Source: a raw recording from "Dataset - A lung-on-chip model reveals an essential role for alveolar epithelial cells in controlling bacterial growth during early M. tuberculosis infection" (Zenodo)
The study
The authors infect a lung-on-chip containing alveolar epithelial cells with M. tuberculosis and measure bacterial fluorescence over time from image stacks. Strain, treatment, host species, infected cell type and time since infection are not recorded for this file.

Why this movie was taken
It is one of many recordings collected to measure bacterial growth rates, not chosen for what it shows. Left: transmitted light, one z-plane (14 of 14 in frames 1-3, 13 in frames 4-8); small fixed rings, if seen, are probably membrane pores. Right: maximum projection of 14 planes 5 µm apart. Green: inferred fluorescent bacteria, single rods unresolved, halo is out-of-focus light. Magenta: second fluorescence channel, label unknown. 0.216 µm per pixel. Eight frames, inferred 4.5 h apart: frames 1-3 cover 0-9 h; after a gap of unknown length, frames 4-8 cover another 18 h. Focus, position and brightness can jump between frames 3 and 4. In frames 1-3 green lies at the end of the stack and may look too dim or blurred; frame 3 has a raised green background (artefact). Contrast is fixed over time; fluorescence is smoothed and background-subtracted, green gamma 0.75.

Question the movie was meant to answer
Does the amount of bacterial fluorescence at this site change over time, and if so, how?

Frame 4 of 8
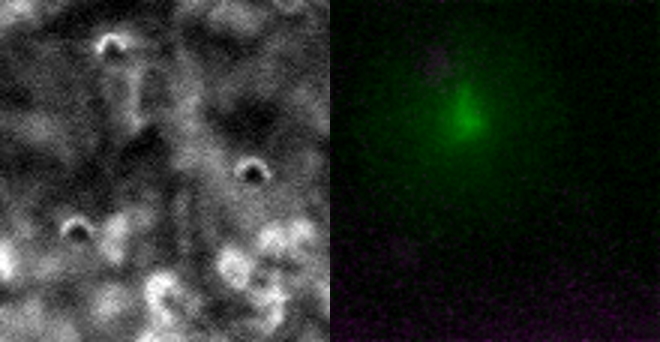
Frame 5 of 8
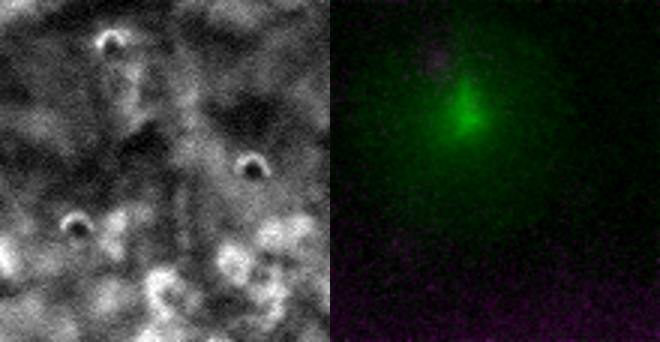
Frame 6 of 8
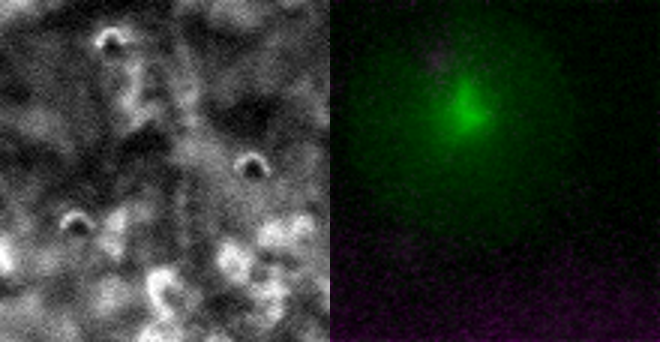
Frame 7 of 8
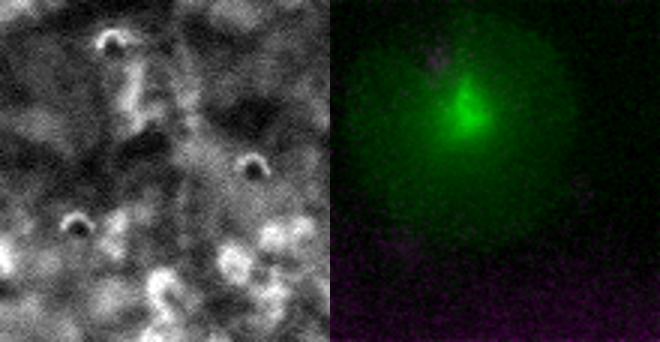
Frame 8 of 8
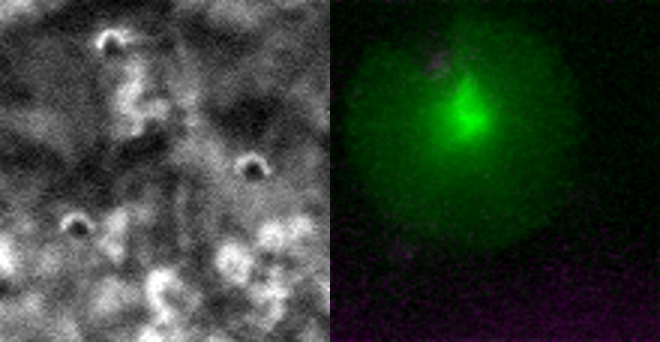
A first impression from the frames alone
The bent transmitted-light structure grows with the bacteria and gains a side lobe where the fluorescent corner lies. In frame 4 a thin bright strand lies over the bacteria. By frames 6-8 it is thicker and lobed, with a lobe extending toward the corner of the fluorescent group. The rounded bodies and pores in the same plane change little, so a general focus or contrast change is a poor explanation. The notes put the rise at about 2-fold in bright area and 2.8-fold in fluorescence. A compact body growing in three dimensions would gain about 2-fold in projected area for a 2.8-fold gain in volume, so the two are compatible. If the structure is the clump, it is a label-free sign of added biomass and favours replication over a rise in reporter per bacillus. Swelling host material around the bacteria could look the same, and one z-plane cannot measure volume.

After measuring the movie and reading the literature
A bright strand thickens where TB bacteria grow
At one site, over about 18 hours, a strand seen in unlabelled light images became thicker and brighter where fluorescence, taken to be tuberculosis bacteria, nearly tripled; it may be the growing clump itself, but swelling of host material is not ruled out and only one of three other sites showed a similar strand.

What would settle this could not be run: no full transmitted stack, host marker or non-replicating control is available. The identity of the strand is therefore untested, and the result is one site, with a similar strand at 1 of 3 others.

What is seen is solid. Between frames 4 and 8 a strand of transmitted-light contrast over the green patch thickens and gains a side lobe. Signal in the green core climbs from 77 to 128 while the halo and distant regions stay flat, and 0 of 8,434 mask placements match it, about 56 independent patches. Rounded bodies, pores and a neighbouring strand do not grow comparably. A brightened frame-4 pattern fits frame 8 poorly, R2 0.23. Bleed-through is unlikely: the halo does not brighten, and the crop-25-5 core darkens as its green rises.

The growth argument is weak. Area gain is 1.6-fold to 4.1-fold depending on threshold, and the strand widens without lengthening. At half of own maximum the strand gains 1.62-fold and the green 1.57-fold, while summed green gains 2.95-fold. The green is a blurred maximum projection and the strand a single plane, so excerpting and projection limit any volume claim, and local z movement could contribute.

Is the strand the clump? Its shape matches the green better than any control location in frames 4, 6 and 8. Against this, the match is not time-specific, and it fails at 3 of 3 other sites, including crop-24-6 where a strand does thicken. The green corner precedes the lobe, which sits about 2.6 um away, partly from a probable channel offset. crop-24-3 gains 2.6-fold green without a clear structure, and crop-25-5 forms a bright rim round a darkening core. I put the clump at about 50%, host remodelling at 33% and z movement at 12%. If the strand is the clump, replication is favoured over a rise in reporter alone, but that step is inference.

The source paper measures growth by summed fluorescence, used poor phase images only to verify the air-liquid interface, and says widefield volumes could not be measured accurately. The nearest paper opened, PMC10642369, shows cords growing in the same kind of chip. Label-free area growth without host cells is established. In a limited search I found no label-free growth measure in this chip. What is left is a modest new case.

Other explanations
1. Host material (vacuole, membrane, lipid, dying-cell debris) swelling or remodelling around bacteria: about 33%. For: the lobe appears after green already fills that corner; shape match is not time-specific; crop-25-5 forms a bright rim round a darkening core. Against: strand shape resembles the green. No marker tests it.
2. The object moving in z into the displayed plane: about 12%. For: one plane per frame, 5 um spacing; appearance changes strongly with focus between frames 3 and 4. The green itself shifts slightly differently from the transmitted image (0.7-1.95 px in y, up to 0.55 px in x). Against: neighbours are stable and change is steady. Local movement is not excluded.
3. Fluorescence leaking into transmitted light: about 2%. Against: no rise in the halo, and a fall in the brighter crop-25-5 core.
4. Global focus, gain, drift or display scaling: under 2%; registered controls are stable.
5. Brightening of an unchanged shape: under 2%; the scaled pattern fails and a lobe appears.

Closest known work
Nearest, PMC10642369 (opened in passages): time-lapse growth of intracellular M. tuberculosis cords in macrophages and alveolar cells of the same kind of chip, with volumetric electron microscopy. Same: elongated aggregates growing in this setting, phase images captured. Differs: growth rate is from fluorescence; no label-free measure in the passages read. Left as new: only that, at one site, a label-free strand thickens alongside the fluorescence.
PMC7735758 (opened): same model and fluorescence growth; no transmitted-light measure.
PMC5319838 (opened in passages): aggregates in human macrophages, phase contrast for cell borders, supplement tracking fluorescence against colony counts; not a chip.
PMC9600446 (opened): fluorescent area as proxy for intracellular number.
PMC12065818 (opened in passages): phase-contrast area growth of BCG and M. smegmatis in microchambers, without host cells.
PMC2882339 and PMC4227065 (abstracts only): axenic microcolonies followed by imaging.

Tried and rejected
- 2-fold area and 2.8-fold fluorescence as a test of three-dimensional growth: gain runs 1.6x to 4.1x with threshold (22x at level 130, where frame 4 has 8 px), so it is not diagnostic.
- Widening without lengthening does not fit uniform growth of a compact body.
- Log slope 1.2 of transmitted excess against green: depends on an arbitrary cutoff and display values.
- Pixelwise correlation of the two changes: 0.37 main, 0.11 crop-24-6, 0.32 crop-24-3, -0.53 crop-25-5.
- Strongest trend location: 8.1 px from the green peak in the main movie, 5.1 px in crop-25-5, but 51.6 px in crop-24-6 (a mobile cell) and 61.3 px in crop-24-3 (edge).
- Shape match in other movies: fails in 3 of 3.
- Time-specific shape match in the main movie: absent.
- Frames 1-3 not measured for the strand, because focus and plane differ.

